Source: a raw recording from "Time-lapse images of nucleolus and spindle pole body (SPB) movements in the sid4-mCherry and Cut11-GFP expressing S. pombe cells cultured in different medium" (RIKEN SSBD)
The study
Live Schizosaccharomyces pombe grown in five media (YEA with 3% glucose as reference, YEA with 0.04% glucose, YEA with 3% glucose and NH4Cl, EMM, EMMG) were imaged to study how nutrients affect movements in the nucleus. Each medium was imaged on a single day.

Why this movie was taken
It is one of several fields of cells in EMM, a minimal medium (ammonium as nitrogen source in the standard recipe). Green is Cut11-GFP, marking the nuclear envelope. Magenta, taken about 5 s after green, is uncertain: the archive lists Sid4-mCherry (spindle pole body) but names the dataset "nucleolus", and the labelled body, about 1 µm wide, is probably nucleolar. Overlap is white; cell bodies are faint background. Spinning-disk frames are 30 s apart, 0 to 30 min, 0.16 µm per pixel (field about 82 µm). Each is a maximum projection of 41 planes 0.2 µm apart, lightly smoothed, so depth is lost and envelopes can look like mottled discs. Contrast is fixed; bleaching and drift are uncorrected. Ten of 61 frames are black (missing files). No stimulus is recorded; temperature and time in medium are unknown.

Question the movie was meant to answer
How do the nuclear envelope and the red-labelled body move and change shape over 30 min in EMM?

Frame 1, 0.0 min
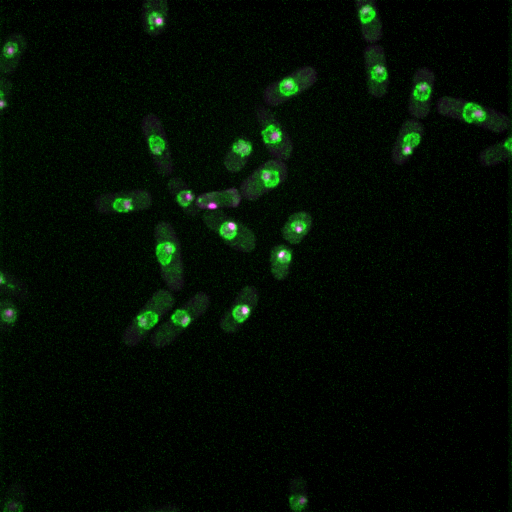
Each fission yeast cell is a walled rod that grows at its tips and normally holds one nucleus near its middle. Cut11, a transmembrane nucleoporin, marks pores across the nuclear envelope and, in other work, also concentrates at spindle pole bodies during mitosis. In interphase, microtubule bundles attached to the envelope push against the cell ends, which centres the nucleus and jostles it [PMC6829894]. Division is closed: the envelope stays largely intact while the spindle stretches it. The movie asks how far the envelope and the second body move and deform over 30 min in EMM, with no stimulus applied.

Most cells appear to be in interphase, each with a single Cut11 outline about 3 µm across and no paired daughter nuclei. Some nuclei are round and others oval or angular, so the envelope is not a rigid sphere. The labelled body usually lies off-centre within the outline, or in a bulge at one end of an upper-right nucleus, and its size fits part of a nucleolus better than a spindle pole body, though projection hides its depth. One cell in the central cluster has no nuclear ring: its rim gives signal in both channels, so that signal is probably autofluorescence rather than Cut11 alone, and its intense body sits against the cell side. It is probably unhealthy or dying.

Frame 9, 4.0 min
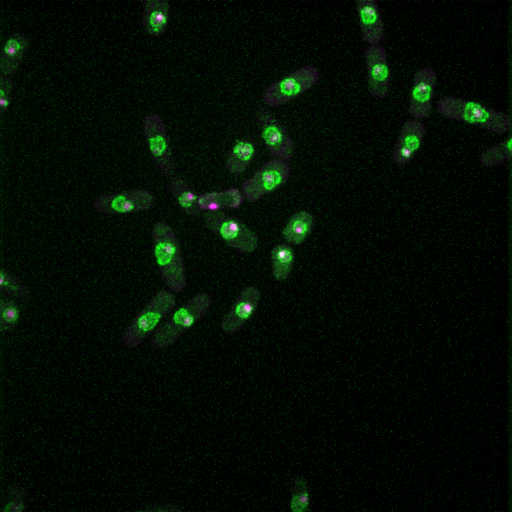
Over these four minutes the nuclei stay close to their starting places while their envelopes keep changing shape, as expected for interphase nuclei held by balanced, fluctuating microtubule forces. Small shifts shared by neighbouring cells are probably drift. In the central cluster, the nucleus just beyond the abnormal cell starts compact and by 2.5 min becomes pear-shaped, with a lobe still present at 4 min, whereas the nucleus above it goes from angular to rounder. Such local, uncoordinated changes suggest a compliant envelope pushed by forces within each cell, although rotation seen in projection could contribute.

The labelled body mostly keeps its side of the nucleus, so it is probably tethered there, as the nucleolus is in other work. In the small nucleus beside the abnormal cell it lies nearer the rim than before. The abnormal cell's body has hardly moved and no nuclear ring has formed, which supports poor health.

The strongest deformation is in an upper-right nucleus whose body fills one end: it lengthens along the cell to about twice its width at 3 min, then shortens again by 4 min. It keeps one body and no nucleus splits into two, so no mitosis is evident.

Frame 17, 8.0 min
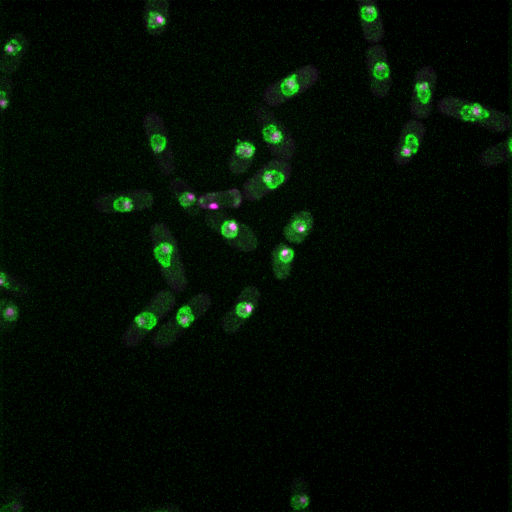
Nuclei keep deforming individually while staying near mid-cell, and some changes now reverse within minutes, which fits fluctuating forces on a flexible envelope better than steady growth or division. In the lower cluster, one compact nucleus has a pinched, two-lobed outline at 7.5 min, but by 8 min it is a single oval. The nucleus in the horizontal cell on the cluster's outer side goes from pointed at 6 min to rounder at 8 min. The large nucleus below it rounds by 6.5 min, then tapers along the cell axis.

In the upper-right group, two neighbouring nuclei lengthen along their cells and remain long at 8 min, perhaps because microtubules push or pull lengthwise. Early mitosis is not excluded, but neither shows separated daughter nuclei. In the cell below them, the labelled body stays in the lobe at one end, supporting tethering and suggesting a softer nucleolar side. The abnormal cell is unchanged.

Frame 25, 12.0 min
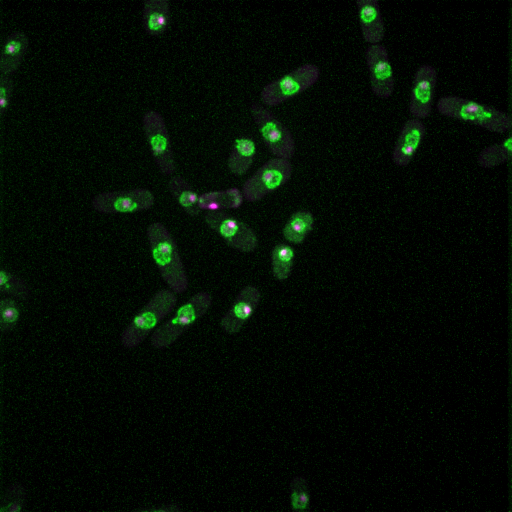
Some nuclei now extend narrow Cut11-positive projections along the cell axis, which points to force concentrated on small patches of a flexible envelope. In the lower cluster, the nucleus that looked pinched earlier is compact again at 10 min, shows a bump by 11.5 min, and by 12 min has a short stalk ending in a bright spot. In the long upper-right cell, the envelope trails toward one cell end from about 9 min and narrows into a stalk that persists through 11.5 min. Meanwhile its labelled body moves about 1 µm, from the stalk side of the nucleus to the other, so this nucleus has probably rotated or rearranged inside: the body's side is not fixed in every cell.

Microtubules acting on an attachment site, perhaps the spindle pole body, could draw out such tethers; pore clusters or excess membrane are alternatives. The labelled bodies remain in the main nuclear volume, so the projections need not carry the nucleolus, which weakens the softer-nucleolar-side idea.

The pinched nucleus beside the long cell becomes a fuller oval, and the large tapered nucleus in the vertical cell broadens by 10 min. The nucleus below that pair stretches to more than twice its width at 11 min, then starts to shorten. These reversals, without daughter nuclei, argue against mitosis in those three.

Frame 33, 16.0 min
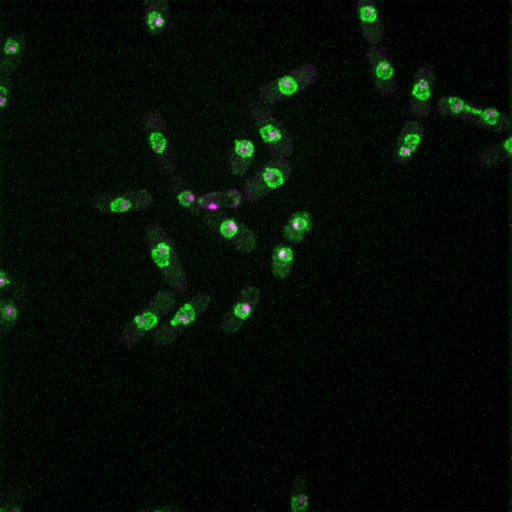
The long upper-right cell is completing closed nuclear division. Its irregular envelope resolves between 12.5 and 13.5 min into two lobes, each with a labelled body. The lobes are about 3 µm apart at 14 min, then separate at roughly 1.2 µm per min, reaching about 5.5 µm by 16 min with a Cut11-positive bridge between them. This fits anaphase B, in which a sliding, elongating spindle drives the poles apart inside a continuous envelope. This cell's earlier stalk may have been an early mitotic deformation, although the spindle is unlabelled and nothing here ties the stalk to it.

The labelled bodies lie within the daughter nuclei, not at their leading tips where spindle poles would sit, which favours a nucleolar identity.

In the lower cluster, by contrast, the stalked nucleus extends its tether until about 14 min, then shortens it to a pointed corner by 16 min without dividing. The cell beneath the upper-right pair has a two-lobed nucleus, but its single labelled body stays in the smaller lobe, so deformation is likelier than mitosis.

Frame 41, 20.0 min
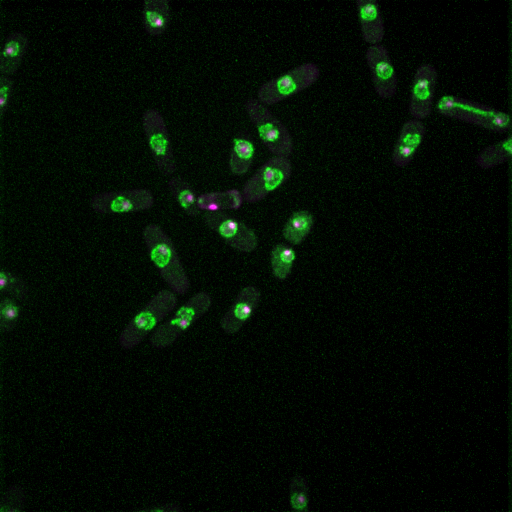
The dividing cell is in late anaphase: its daughter nuclei separate from about 5.5 to 7 µm by 18 min and about 8.5 µm by 20 min, slowing steadily from over 1 to about 0.6 µm per min as they near the two cell ends. The slowing probably reflects a spindle near its full length or nuclei running out of room. A thin Cut11-positive bridge still links them, so envelope separation is not yet evident. Each small daughter keeps a labelled body.

In the lower cluster, the stalked nucleus keeps a bright knob until 18 min, is most compact at 18.5 min, then projects again at one corner by 19.5 min. Its labelled body changes shape too: it draws out to about 2 µm and resolves into two unequal parts at 18.5–19 min, then is a single compact spot again by 20 min. A body remodelled inside a deforming envelope could mean early mitosis, but parts that rejoin are not yet segregation, and transient force remains possible.

The large nucleus in the vertical cell merges its lobes into one oval by 18 min and then rounds up, whereas the two-lobed nucleus beneath the upper-right pair persists without separating, supporting interphase deformation.

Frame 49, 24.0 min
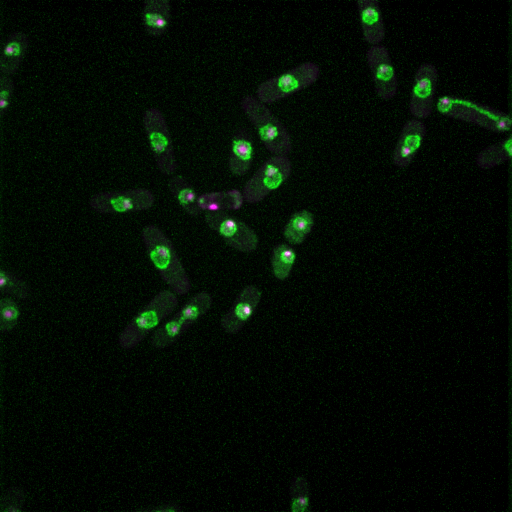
A second cell has entered closed nuclear division: the formerly stalked nucleus in the lower cluster is still jagged at 20.5 min, lengthens with its labelled body splitting in two at 21 min, becomes two touching lobes by 22 min, and then separates to nearly 4 µm centre to centre by 24 min. A narrow Cut11-positive bridge joins the daughters, each holding a labelled body. Their speed, about 0.9 µm per min, is slower than the first division's early rate but still fits spindle-driven anaphase B. The stalk may therefore have been an early mitotic deformation rather than an interphase tether, though the order of events alone does not prove it.

In the first dividing cell, separation creeps from about 8.5 to just under 10 µm with the daughters near the cell ends. Its bridge is still continuous but bows more clearly from about 22.5 min, probably because the spindle buckles against the ends or the membrane slackens.

The large nucleus in the vertical cell narrows and becomes lobed at 22–22.5 min, then is oval again by 23.5 min, so irregular shape alone does not predict division.

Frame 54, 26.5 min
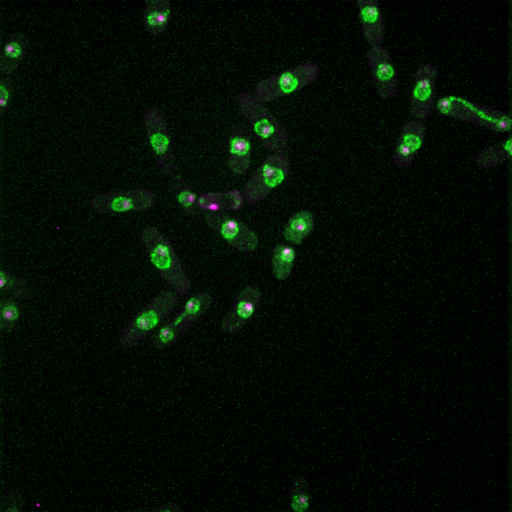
The second dividing cell, in the lower cluster, is in steady anaphase B. Its daughter nuclei move from about 4 to 6 µm apart, still about 0.9 µm per min with no sign of slowing, so the spindle is probably still sliding and elongating. Cut11 marks rounder daughters and a longer, thinner bridge, as expected if continuous envelope is being drawn out between them. By 26.5 min the bridge's Cut11 signal dips sharply beside one daughter while staying bright mid-bridge, so pores are already unevenly spread along it. Each daughter keeps its labelled body.

In the first dividing cell, separation has stalled near 10 µm, yet the bridge goes from a gentle bow to an S-shape. Its contour therefore appears to lengthen while its ends stay put, which favours a spindle still growing and buckling between nuclei blocked at the cell ends. Slack membrane after spindle disassembly remains possible without a tubulin marker. The bridge shows no clear break.

Interphase nuclei only reshape locally: the two-lobed nucleus beneath the upper-right pair keeps its single body in the smaller lobe and does not separate, still supporting deformation over mitosis.

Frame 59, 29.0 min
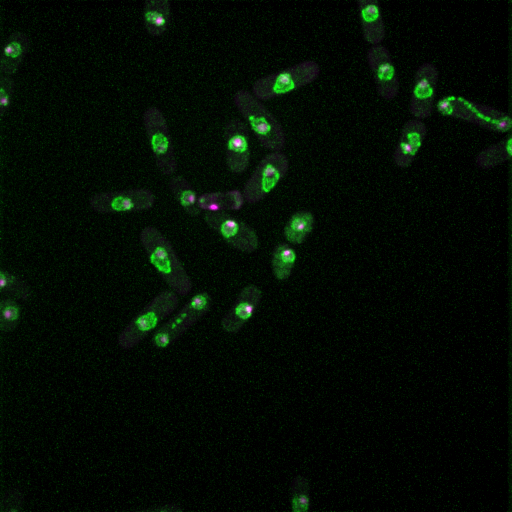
The second dividing cell is still in anaphase B: its daughter nuclei move from about 6 to just over 8 µm apart, near 0.9 µm per min, as expected for a spindle still elongating. Its Cut11 bridge has a dim gap beside one daughter at 27 min, and by 28.5–29 min is a short row of spots mid-cell with dim gaps next to both. Pores are probably retained in the central bridge while its flanks are left pore-poor. In other work, pores with Cut11 occupy the bridge midzone and are then dismantled in steps, opening the envelope locally late in mitosis [PMC8967992]; Cut11 gaps alone do not prove that opening here.

The first dividing cell remains stalled near 10 µm. Its curved bridge also looks more beaded but still spans both daughters, and it bends further: its contour lengthens from about 10.2 to 10.6 µm while the nuclei stay equally far apart. That is what a spindle still elongating and buckling would do, though slack membrane is not excluded.

Several single nuclei deform: in the central cluster one projects a bright-tipped corner opposite its labelled body, and the nucleus below it narrows lengthwise. Without daughters, force on a flexible envelope or early mitosis could explain either.

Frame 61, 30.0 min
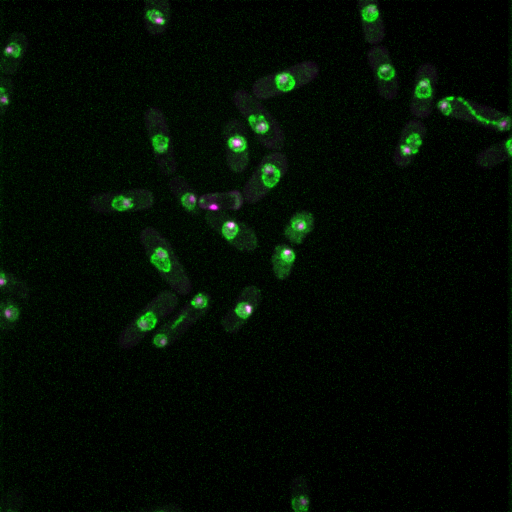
The second dividing cell is still separating its nuclei, now perhaps more slowly: the daughters go from just over 8 to nearly 9 µm apart as they near the cell ends, though a minute is too short to establish slowing. Its mid-cell row of Cut11 spots becomes a nearly continuous streak about 3 µm long, so the beading did not mark lasting fragmentation. The dim flanks persist, still consistent with pores retained centrally and thin or pore-poor membrane beside each daughter; severing is not shown.

The first dividing cell's nuclei remain stalled just under 10 µm apart, but its bridge curves more strongly and its contour grows to about 11 µm. A spindle that is still elongating between blocked nuclei is the likelier reading, with slack membrane as the alternative. The bridge spans both daughters, so envelope separation is not evident by the end.

In the central cluster, the bright-tipped projection broadens into a blunt, notched lobe, the narrow nucleus below fills out to an oval, and the angular nucleus above rounds up. These relaxations within a minute favour transient forces on a compliant envelope, without excluding early mitosis. Labelled bodies largely keep their sides, supporting tethering.

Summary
Fission yeast keeps its single nucleus near mid-cell, probably by balanced microtubule pushing, and divides it inside a largely intact envelope. Through 30 min in EMM, most cells kept one nucleus near mid-cell while Cut11 outlines became oval, angular or lobed and often relaxed within minutes, suggesting a compliant envelope under fluctuating forces. The labelled body generally kept its side of the nucleus.

Two cells divided their nuclei. In the upper-right group, lobes resolved by 13.5 min, moved apart at about 1.2 µm per min, slowed steadily after 16 min and stalled just under 10 µm by 24 min; their Cut11-positive bridge then kept bending and lengthened to about 11 µm by 30 min. In the lower cluster, two touching lobes appeared by 22 min and separated at about 0.9 µm per min to nearly 9 µm by 30 min. Spindle elongation (anaphase B) probably drove both. Each daughter received a labelled body, though the spindle itself was unlabelled. Neither envelope was shown to sever, and neither cell was seen to complete cytokinesis. One abnormal cell lacked a nuclear ring throughout.

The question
The movie answers this partly. Interphase envelopes changed shape individually but moved little along the cell; compare single nuclei at 0, 8, 20 and 30 min. Some apparent movement accompanied whole-cell shifts. The labelled body mostly travelled with its nucleus and kept its side, consistent with tethering. The exceptions came before division: in the first cell it moved about 1 µm across the nucleus between 7 and 10.5 min, and in the second it drew out into two parts at 18.5–19 min, rejoined by 20 min and split from 21 min. In one small cell of the central cluster the body brightened more than twofold after 12 min as the cell appeared longer, perhaps because the cell tilted. Large movements came with division: 12.5–20 min and onward in the first cell, 20.5–30 min in the second. A body inside each daughter, rather than at its leading tip, favours a nucleolar identity without proving it. Projection hides rotation and depth, the 30 s interval misses fast motion, and one field cannot show an effect of EMM.

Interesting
1. The two bridges differ: one stays continuous and lengthens by bending after separation stalls, while the other keeps a central Cut11 streak with a dim flank at one end from 26.5 min and at both from 28.5 min. The bent bridge probably reflects a spindle still elongating between blocked nuclei; the dim flanks suggest pore redistribution before local envelope opening, as described elsewhere [PMC8967992]. In one cell in the reference medium, the bridge bent little and broke up mid-bridge about 15 min after the lobes parted. The difference is clear, its cause uncertain. Tubulin, a second nucleoporin and a soluble nuclear reporter would test this.

2. One nucleus in the upper-right group keeps its labelled body in a bulge or lobe at one end for all 30 min, while repeatedly stretching to twice its width or more and shortening again, without dividing. The nucleolar region may deform separately, or excess membrane may gather there. The persistence is clear; the mechanism is a guess. Confirmed nucleolar and chromatin markers, 3D imaging and brief microtubule depolymerisation could test it.

3. Both dividing nuclei were irregular beforehand, with a tail or stalk. This could be early mitotic force, but non-dividing nuclei also deformed, and a nucleus in the reference medium kept a stalk for 30 min without dividing, so confidence is low. Tracking many cells with tubulin and spindle-pole markers would test whether it predicts mitosis.

